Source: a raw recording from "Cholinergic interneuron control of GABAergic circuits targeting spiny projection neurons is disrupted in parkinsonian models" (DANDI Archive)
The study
The authors ask how cholinergic interneurons control the intrastriatal GABAergic circuits that target spiny projection neurons, comparing healthy mice with mouse models of Parkinson's disease. In this part, electrically evoked acetylcholine release was imaged in 280 µm sagittal brain slices, with repeated trials per field.

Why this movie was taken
It is one trial of many, collected to compare acetylcholine signals between control and model mice. This is a Parkinson's model C57BL/6 male (keyword: dopamine depletion; exact model not stated), mouse 2, slice 1, field 3, trial 1. Any drug present is not stated in the caption. Two-photon imaging at 920 nm of GRAB-ACh3.0, a membrane sensor that brightens on binding extracellular acetylcholine. Left: fluorescence, fixed contrast. Right: dF/F against the 3 s before the pulse, black -20%, white +150%. The field is a disc 50 µm across; black corners and central dot are unscanned. Displayed pixels are 0.13 µm. 196 frames, about 0.05 s apart, 0 to 10.02 s; one electrical pulse is logged at 4.95 s, from a bipolar electrode outside the field. Frames are smoothed in space and over 3 frames in time, which blurs fast onsets; fine flicker is photon noise. Motion and bleaching are uncorrected. No structures are labelled.

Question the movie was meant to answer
Does the acetylcholine sensor signal change around a single electrical pulse in this field, and if so when, where, how much and for how long?

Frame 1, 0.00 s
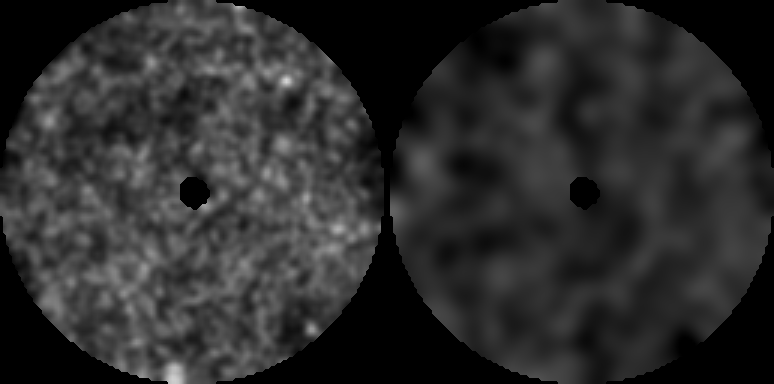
The striatal neuropil here is at rest, about five seconds before the pulse, with extracellular acetylcholine presumably at its spontaneous level. GRAB-ACh3.0 sits in the membranes of expressing cells and fills the 50 µm disc with a fine mesh, as expected for densely packed dendrites, axons and spines too thin to resolve. The dimmer patches may be cell bodies or fibre bundles with little sensor membrane, though nothing identifies them.

In striatum, most acetylcholine comes from cholinergic interneurons, a few percent of the neurons, whose axons branch so densely that almost any small volume lies near a release site. They fire tonically, and acetylcholinesterase clears what they release quickly. Acetylcholine acts on muscarinic receptors on spiny projection neurons and terminals, and on nicotinic receptors on GABAergic interneurons and dopamine axons. Dopamine normally restrains these cells partly through D2 receptors, a brake that should be weakened in this Parkinson's model.

The pulse should excite cholinergic axons directly and test how much they release and how fast the signal decays. For now dF/F lies about 8% above the later baseline across the whole field; an offset this even more probably reflects sensor not yet bleached by the laser than a raised acetylcholine level. The shallow mottling is mostly photon noise, so no release site stands out. Resting fluorescence cannot give the absolute acetylcholine concentration.

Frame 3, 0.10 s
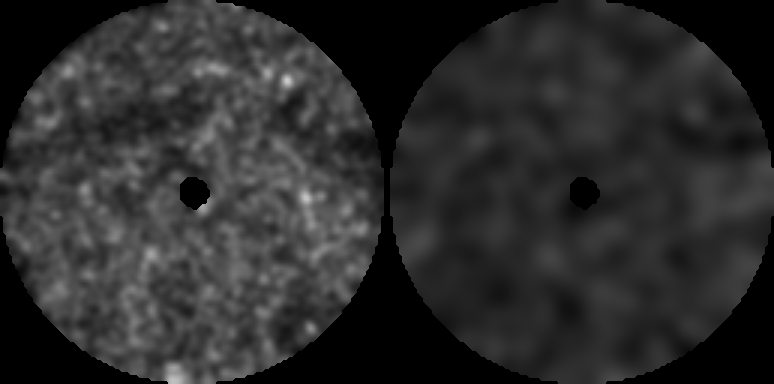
The neuropil stays at rest, with no acetylcholine transient above the noise in this tenth of a second. The faint dF/F patches fade or shift from frame to frame instead of growing and spreading from a fixed site, so they do not mark release; the flatter map probably reflects more complete temporal averaging after the first frame, not a fall in acetylcholine, since the field average stays near 8%.

A flat signal does not mean the cholinergic axons are silent. If interneurons are firing out of step, their small releases could blend into a steady background that a baseline-normalised signal hides, and single-site events could be lost in the noise.

The dim band above the centre and several bright puncta hold their places, so they are real structures. The band probably holds less sensor membrane, but the puncta could be dense sensor or autofluorescent material, and resting light alone cannot tell which.

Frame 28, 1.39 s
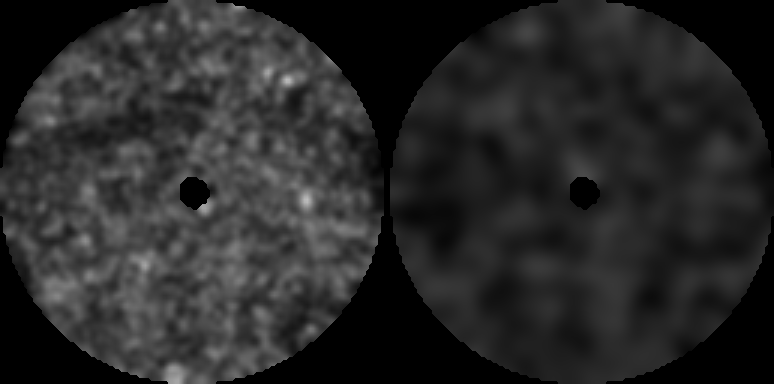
The striatal neuropil stays at rest for the next 1.3 s, with no spontaneous acetylcholine transient rising above the noise. dF/F drifts evenly down from about 8% to 3% across the disc, while its patches, including the darker one at the left edge now, change place between frames rather than building and decaying at one site. Several dark spots fall in or near the dim, sensor-poor band and patches, where few photons make the ratio less reliable, so they are poor evidence for local falls in acetylcholine.

This quiet stretch argues against a large synchronous burst of interneuron firing here, which would probably lift the whole field because their axons overlap so densely. Asynchronous tonic release remains possible. The even downward drift is more likely early bleaching of the sensor than falling acetylcholine tone, because recordings from other fields, including a control mouse, open with a fade of similar size. It means the resting reference is still settling, and a slow change in tone of a few percent could hide within it.

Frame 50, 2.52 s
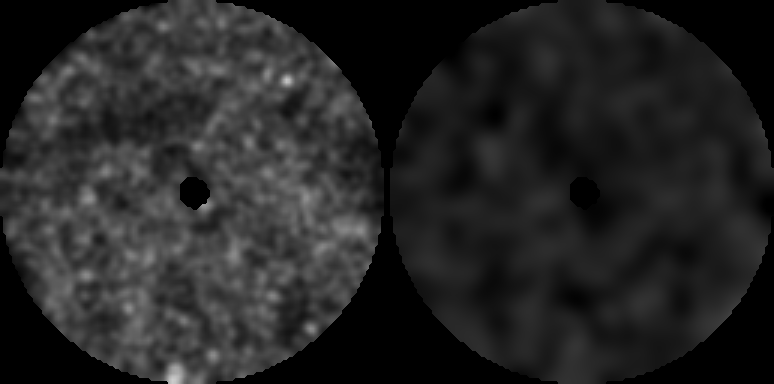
The striatal neuropil remains at rest, with no acetylcholine transient above the noise between 1.39 and 2.52 s. Slight dF/F rises and dips across the disc change place within a few frames, and the earlier dark patch at the left edge does not persist, which fits photon noise better than release or a local loss of acetylcholine. The field average settles from about 3% to just below zero, continuing the slow, even fade. The sensor-poor band and the brightest punctum keep their positions, so the same tissue is still in focus.

From 1.95 s the frames belong to the baseline itself, so an average near zero is now partly built in; only a brief departure from it would be informative, and none appears. Cholinergic interneurons pace at a few spikes per second in slices, and dopamine loss has been reported to slow them after 6-OHDA lesion (PMC7380940) or to raise their ongoing activity (PMC5897332). This trace cannot tell steady, unsynchronised firing from silence, so it does not show whether tone is altered here.

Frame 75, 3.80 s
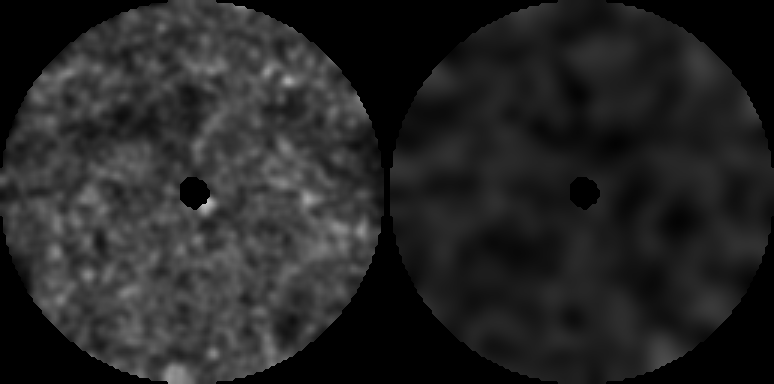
The striatal neuropil stays at rest through 3.80 s, with no acetylcholine transient above the noise. Brief dF/F rises, such as one of about 25% toward the right edge at 3.19 s, are gone by the next sampled frame, and others as large appear at the dim rim elsewhere, so they do not mark release sites. The sensor-poor band persists, and the resting mesh now loses only about 1% of its brightness, so bleaching or drift is unlikely to distort the coming comparison much.

This quiet matters for the pulse, about 1.1 s away. In other striatal work, acetylcholine released shortly beforehand acts on muscarinic M2/M4 autoreceptors on cholinergic terminals and reduces further release. With no large burst seen here, the terminals have probably not been newly depressed by one, although ongoing tonic release could still hold them partly inhibited, and this movie cannot measure that.

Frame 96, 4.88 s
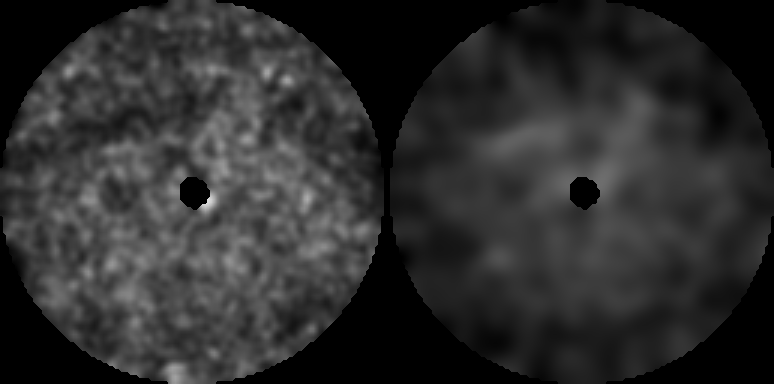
Cholinergic axons have most likely just released acetylcholine in response to the pulse. dF/F is flat through 4.83 s, then at 4.88 s it rises to about 20-35% over the central neuropil, and the fluorescence lifts with it. This rise is broad and coherent, unlike the earlier shifting patches. It appears just ahead of the logged 4.95 s, but three-frame averaging probably draws in the first post-pulse light, so a spontaneous early release is the less likely reading.

The flat outer rim does not show acetylcholine spreading outward from the centre: if the disc is scanned in a spiral ending at its middle, the rim was sampled before the pulse and the centre after it. The brighter streaks may reflect local release or better-responding membrane. The one bordering the sensor-poor band lies in neuropil of ordinary resting brightness, so a low baseline does not explain it.

Breadth across tens of micrometres suggests many terminals releasing together, probably through direct axonal excitation. Averaging with pre-pulse light makes this first rise look smaller than it was.

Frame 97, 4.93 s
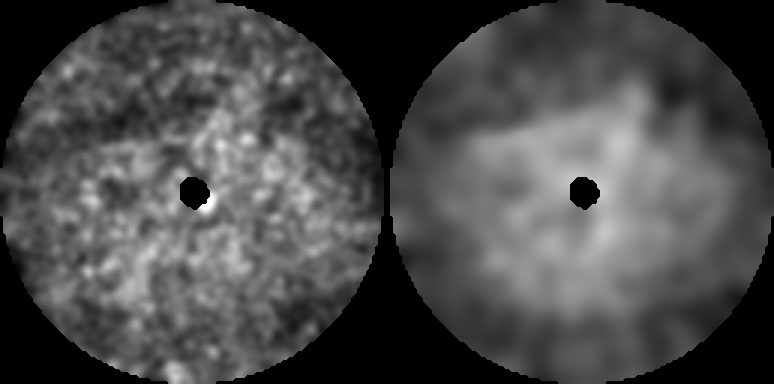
Acetylcholine is now bound to sensor across most of the central neuropil, as expected if the pulse fired many cholinergic axons together and calcium entry released their vesicles within milliseconds. dF/F climbs from roughly 20-35% to about 70-100% in one frame, and raw fluorescence brightens too. Frame averaging and the sensor's binding time slow this apparent rise, so it does not give the release rate.

The response merges across the neuropil instead of expanding from one point, fitting dense, overlapping release sites. Its brighter patches could be local release or better-responding membrane. The rim, at only about 20-25%, still fits scan timing, but the sharp upper edge follows the sensor-poor band, so that boundary is probably anatomical, perhaps a fibre bundle or cell body. The band rises only about 25-35%, far less than the 80% in the neuropil just beside it.

Acetylcholinesterase should already be clearing transmitter, but no decay is visible yet.

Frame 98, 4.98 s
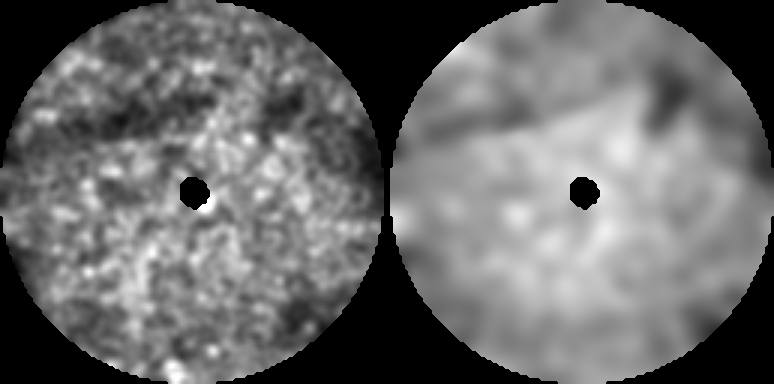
Acetylcholine is now bound to sensor across nearly the whole field, so the pulse recruited release around the centre as well as within it. dF/F in the outer neuropil jumps from roughly 15-40% to 50-85%, while the centre gains less, reaching about 100-125%. This late catch-up supports scan timing over slow outward diffusion, and the same centre-first order appears in other fields, including a control mouse. The slowing central rise suggests the sensor response is nearing its peak, as release ends and transmitter is cleared, although frame averaging also shapes it.

Neuropil beyond the sensor-poor band now responds too, so the sharp edge I noted marks a narrow, weakly responding structure rather than the limit of release. The band reaches only about 50-60%, and a patch beside its far end about 20-25%. That patch is not simply sensor-poor: it holds the brightest resting punctum, which hardly brightens, so its light is probably autofluorescence or sensor hidden inside a cell. The band may be a fibre bundle or cell body, and background light could dilute its ratio, so less acetylcholine there is not established. Small bright spots in this single frame are not yet reliable release sites.

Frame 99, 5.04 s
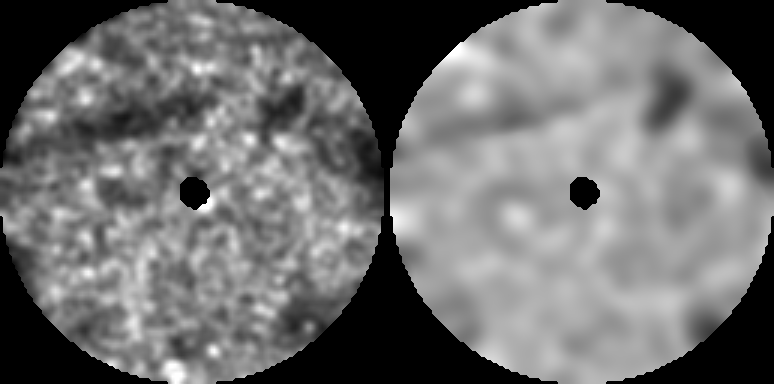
The acetylcholine response appears to have reached its peak: sensor occupancy is now similar across most of the neuropil, averaging near 90%, with the centre starting to fall as the periphery finishes rising. Central dF/F slips from about 100-125% to 85-105%, while most of the outer neuropil climbs from 50-85% to roughly 70-105%. Diffusion from centre to rim could look like this, but acetylcholine is unlikely to travel some 20 µm in 50 ms; in other preparations its signal falls off with a length constant of about 1 µm around a release site (PMC8878708). Different sampling times within each scan explain it better.

The central fall probably marks the end of synchronous release, with clearance outpacing any further output. The sensor must itself unbind, so free acetylcholine has probably dropped further than the sensor shows; one frame cannot give a decay rate.

The sensor-poor band and the patch by its end still respond weakly. A spot near the centre stays at about 120-125%, but consecutive frames share averaged data, so a release hot spot is unproven.

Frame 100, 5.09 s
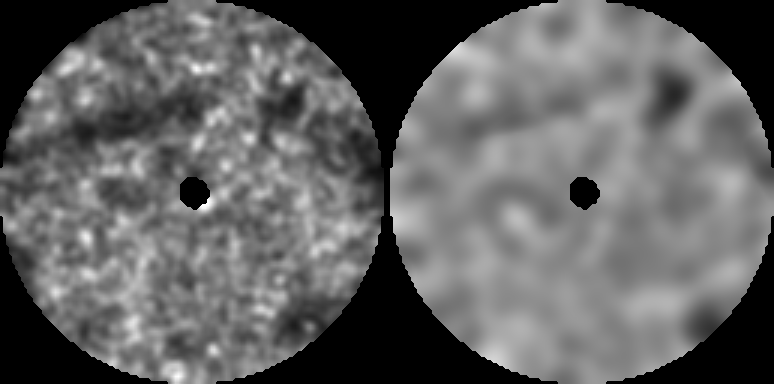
Acetylcholine is now being cleared across the field: sensor occupancy is falling in the outer neuropil as well as the centre, so removal outpaces any remaining release. Central dF/F drops from about 85-105% to 60-85%, and most of the outer neuropil from 70-105% to about 60-95%, with raw fluorescence dimming too. The rim starts to fall about one frame after the centre, which again fits scan timing better than a wave of transmitter travelling outward.

Such a broad fall fits diffusion away from release sites together with acetylcholinesterase acting throughout the neuropil. Modelling suggests that diffusion dominates close to a release site (PMC8878708), while in striatal slices a drug that inhibits the enzyme prolongs the single-pulse signal of this sensor (PMC13449880). Nothing suggests a second round of release.

The spot near the centre also declines, to about 100-105%, but stands out from a surround now near 75%. Its persistence makes a real local difference more likely, though stronger release, slower clearance and better-responding membrane remain indistinguishable. The sensor-poor band and neighbouring patch still respond weakly.

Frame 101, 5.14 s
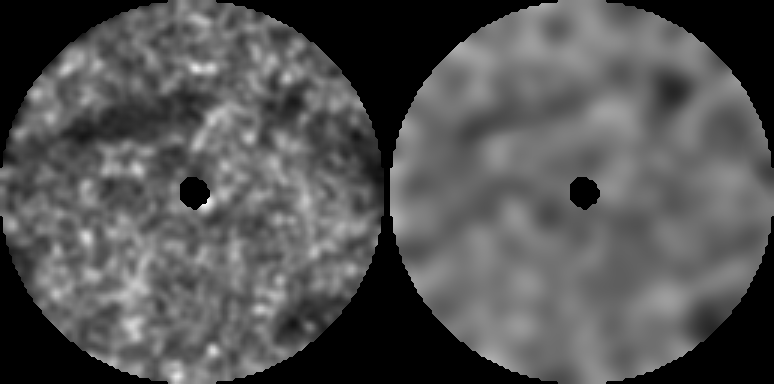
Acetylcholine clearance continues across the neuropil, with no sign of renewed release. In one frame dF/F drops from about 60-85% to 40-70% near the centre, and from 60-95% to roughly 45-75% in most of the outer neuropil. Losing about a quarter of the signal per frame without a plateau fits one brief release followed by clearance, with the sensor's own unbinding probably limiting the fall seen here.

The spot near the centre falls to about 75-80%, and several other small patches now match or exceed it, including one near the upper left rim at almost 90%. The spot is therefore one of several local differences rather than unique. Much of this patchiness persists across frames that share no averaged data, so noise alone does not explain it; uneven release, clearance or sensor responsiveness remain possible. The sensor-poor band and neighbouring patch remain low.

In healthy striatum, such a burst can drive dopamine axons through nicotinic receptors, and dopamine then restrains interneurons through D2 receptors. Depletion should weaken that loop, but D2 signalling probably acts too slowly to shape these first 0.2 s, so this early fall does not test it.

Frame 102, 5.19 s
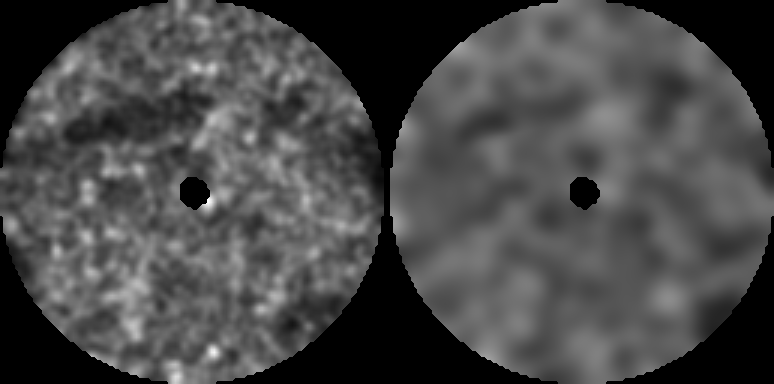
Acetylcholine signalling keeps fading across the whole field, and by about 0.24 s after the pulse the neuropil has lost more than half its peak response. dF/F falls from about 45-60% to 30-45% near the centre and from 55-70% to roughly 40-55% in most of the outer neuropil. The proportional loss per frame is similar to the last, so the decay looks roughly exponential, with a time constant near 0.2 s. That fits one brief release followed by hydrolysis, with sensor unbinding probably setting much of this pace, so it should not be read as the speed of acetylcholinesterase itself.

The decline is patchier, but noise now makes up more of the contrast. One spot beside the sensor-poor patch near the lower rim stays at about 70%, down from about 80%; it may reflect slower local clearance or better-responding membrane, but overlapping frame averages leave this unproven. The sensor-poor patch itself is near 0-10%, close to baseline.

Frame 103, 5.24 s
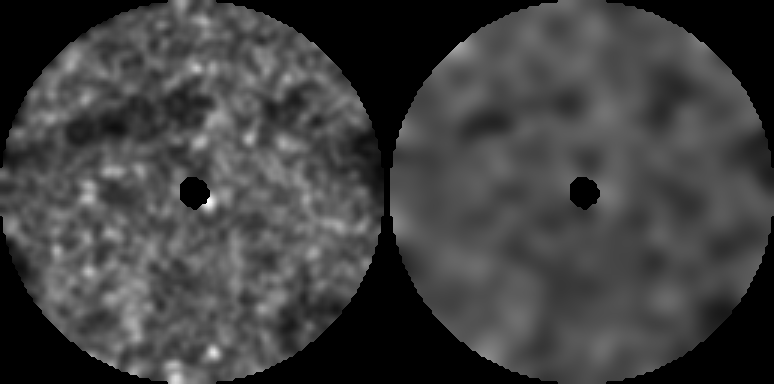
Acetylcholine signalling keeps decaying towards rest about 0.29 s after the pulse, with no second rise to suggest renewed release. dF/F slips from about 40% to just over 30% on average, with centre and outer neuropil now level, close to the pace implied by the earlier 0.2 s time constant.

The spot beside the lower sensor-poor patch drops from about 70% to 45-50%, nearly rejoining its surround, so my suggestion of slower clearance there now looks weak; noise is more likely. A small area bordering the unscanned centre remains somewhat higher, but is also falling. Parts of the sensor-poor band are near baseline, as their small response would predict.

In other striatal work, nicotinic receptors on GABAergic interneurons let a cholinergic burst inhibit spiny projection neurons disynaptically (PMC9142149). If that circuit was recruited here, its fast drive has probably largely passed while the sensor is still emptying; slower muscarinic effects could outlast both.

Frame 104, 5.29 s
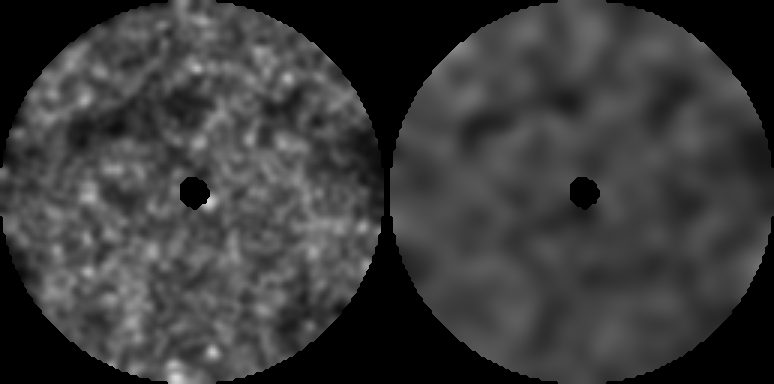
Acetylcholine signalling keeps fading across the neuropil about 0.34 s after the pulse, still without a second release. dF/F slips from about 20-35% to 15-30% near the centre and from 30-45% to roughly 25-35% in most of the outer neuropil, about a quarter to a third of peak. The steps are getting smaller as the remaining signal shrinks, which fits the same roughly exponential decay better than a new, slower phase.

The area bordering the unscanned centre falls to about 30-35%, close to its surround, so prolonged local release there is now unlikely. The sensor-poor band, a dim patch beyond it and the dim tissue at the right edge lie near baseline, repeating their weak responses.

In other work, cholinesterase splits acetylcholine into acetate and choline, which terminals take back up to rebuild transmitter. Muscarinic autoreceptors may now be limiting further release, but the smooth decay could equally mean that the axons fired just once.

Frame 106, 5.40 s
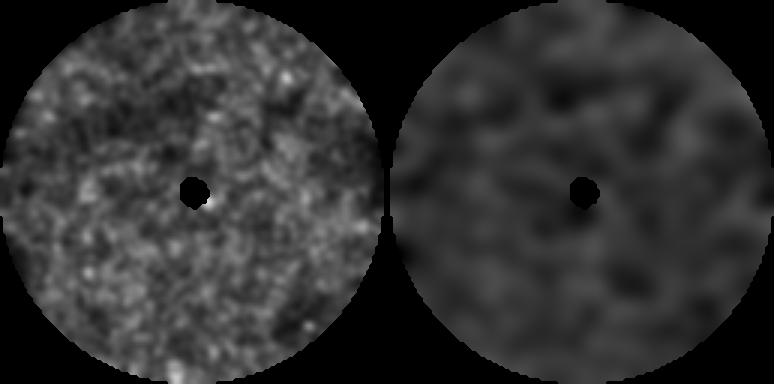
Acetylcholine signalling has nearly returned to its resting level by about 0.45 s after the pulse, and no second release interrupts the fall. Across 5.34 and 5.40 s, dF/F slips from about 15-30% to 10-20% near the centre and from 25-35% to roughly 10-25% in the outer neuropil, little more than a tenth to a quarter of peak. The 0.2 s time constant still describes this well, with no slow tail yet, so spillover that outlasts hydrolysis is not evident.

Tissue bordering the unscanned centre, among the last to stay raised, now includes a patch near or below baseline, which confirms that its earlier excess was not lasting release. Dips slightly below zero there and in the sensor-poor band are probably noise rather than suppressed acetylcholine tone.

In other striatal work, interneurons pause after synchronous excitation, which could lower tone below rest; a field-wide undershoot would be the sign of that, and none is present so far.

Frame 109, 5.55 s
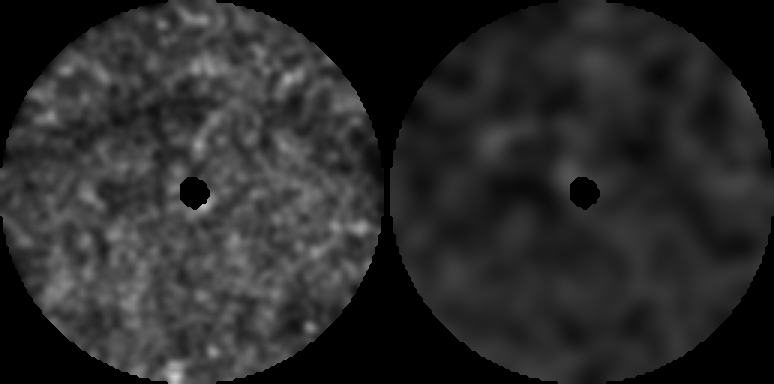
Acetylcholine signalling is almost back to rest about 0.6 s after the pulse, with bound sensor still declining and no sign of renewed release. Mean dF/F falls from about 13% to 5% over most of the neuropil, and raw fluorescence dims slightly. A 0.2 s decay from the peak predicts about 7% by now, so one brief release followed by clearance still explains the trace, and no slow tail is evident.

The remaining mottling again resembles the pre-pulse noise. A patch of neuropil between the centre and the upper right rim stays near or slightly below baseline across frames that share no averaged data, so it may respond weakly now or have shifted slightly in focus; a local fall in acetylcholine is not established.

A post-burst pause in the interneurons would appear as a shared drop below rest. Scattered dips do not show one, but the emptying sensor could still mask a small undershoot.

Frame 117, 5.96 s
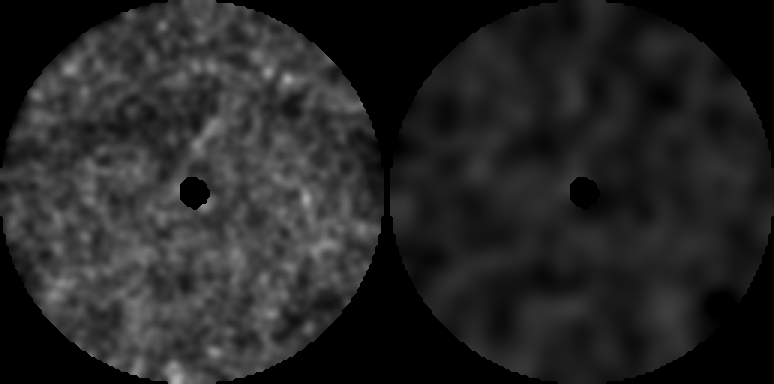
Acetylcholine signalling has returned to about its resting level by 1 s after the pulse. Mean dF/F drifts from roughly 0-10% to near zero over most of the neuropil by about 5.8 s and stays there. A 0.2 s decay predicts under 1% by now, so a single brief release followed by clearance accounts for the whole transient, with no slow tail or second release.

Small rises bordering the unscanned centre switch sides between frames, so they are not renewed release. The low patch toward the upper right rim does not hold steady either, which weakens my suggestion of a stable weak response or focus shift there. A new dip near the lower right rim accompanies dimming of a bright punctum, more likely noise or slight movement than local acetylcholine loss.

With the sensor now largely emptied, an interneuron pause should be easier to detect, yet no clear field-wide undershoot appears. A pause could still be missed if resting acetylcholine barely occupies the sensor.

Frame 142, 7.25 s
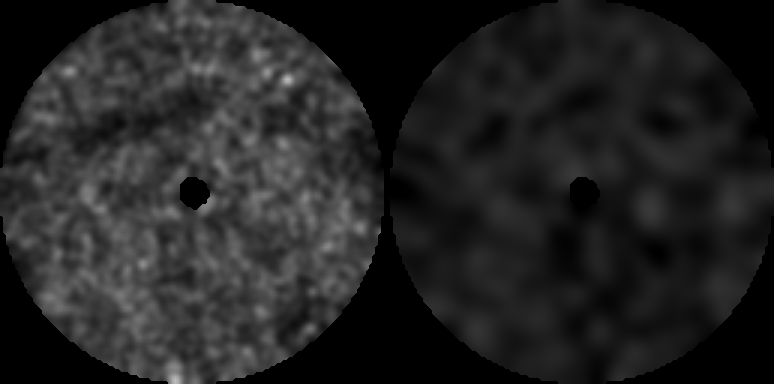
Acetylcholine signalling stays at about its resting level from 1 to 2.3 s after the pulse, with no delayed release and no clear shared undershoot. Mean dF/F eases to about 2% below baseline by 7.25 s; this is the slow fade that ran before the pulse, so bleaching explains it better than a fall in tone. The dip near the lower right rim is gone by 6.17 s, supporting noise or brief movement, and the two small rises right of centre at 7.25 s are absent at 7.04 s, so they do not mark release.

In other striatal work, a pause after excitation can be recorded from interneurons in slices, and it is lost in parkinsonian mice made dyskinetic by L-DOPA (PMC12187130). Neither a pause nor a synchronous rebound is evident here, but asynchronous firing could resume without lifting the averaged signal. This flat trace therefore shows that the evoked release has ended, not that the interneurons are silent or that their pause is lost.

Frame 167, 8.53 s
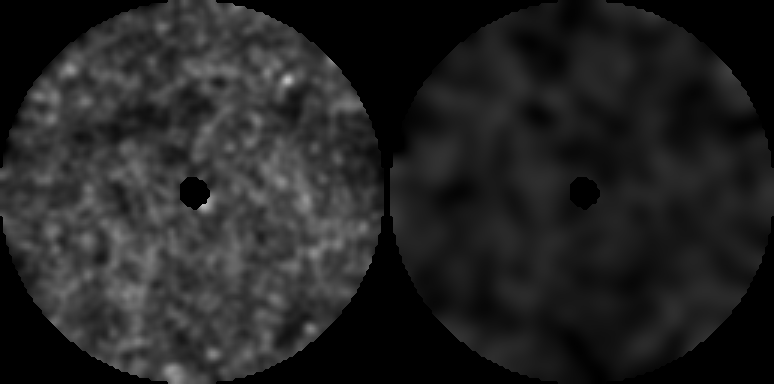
Acetylcholine signalling stays at about its resting level from 2.3 to 3.6 s after the pulse, with no delayed release or shared undershoot above the noise. Mean dF/F lies about 2% below baseline, and its small rises and dips change place between frames. The dips that recur around the sensor-poor band vary in shape and position, as expected where few photons make the ratio unreliable. The slight darkening I noted at 7.25 s deepens by well under 1%, so slow bleaching accounts for it and a growing loss of acetylcholine tone is not needed.

Cholinergic terminals are probably recovering while the signal is flat, refilling vesicles and shedding any autoreceptor inhibition left by the burst. In other work, dopamine lesion reduces M4 autoreceptor function in these interneurons (reviewed in PMC11578179), which could favour more release. One pulse cannot test that here: it would take a second pulse, or comparison with control mice, to show whether this brake has changed.

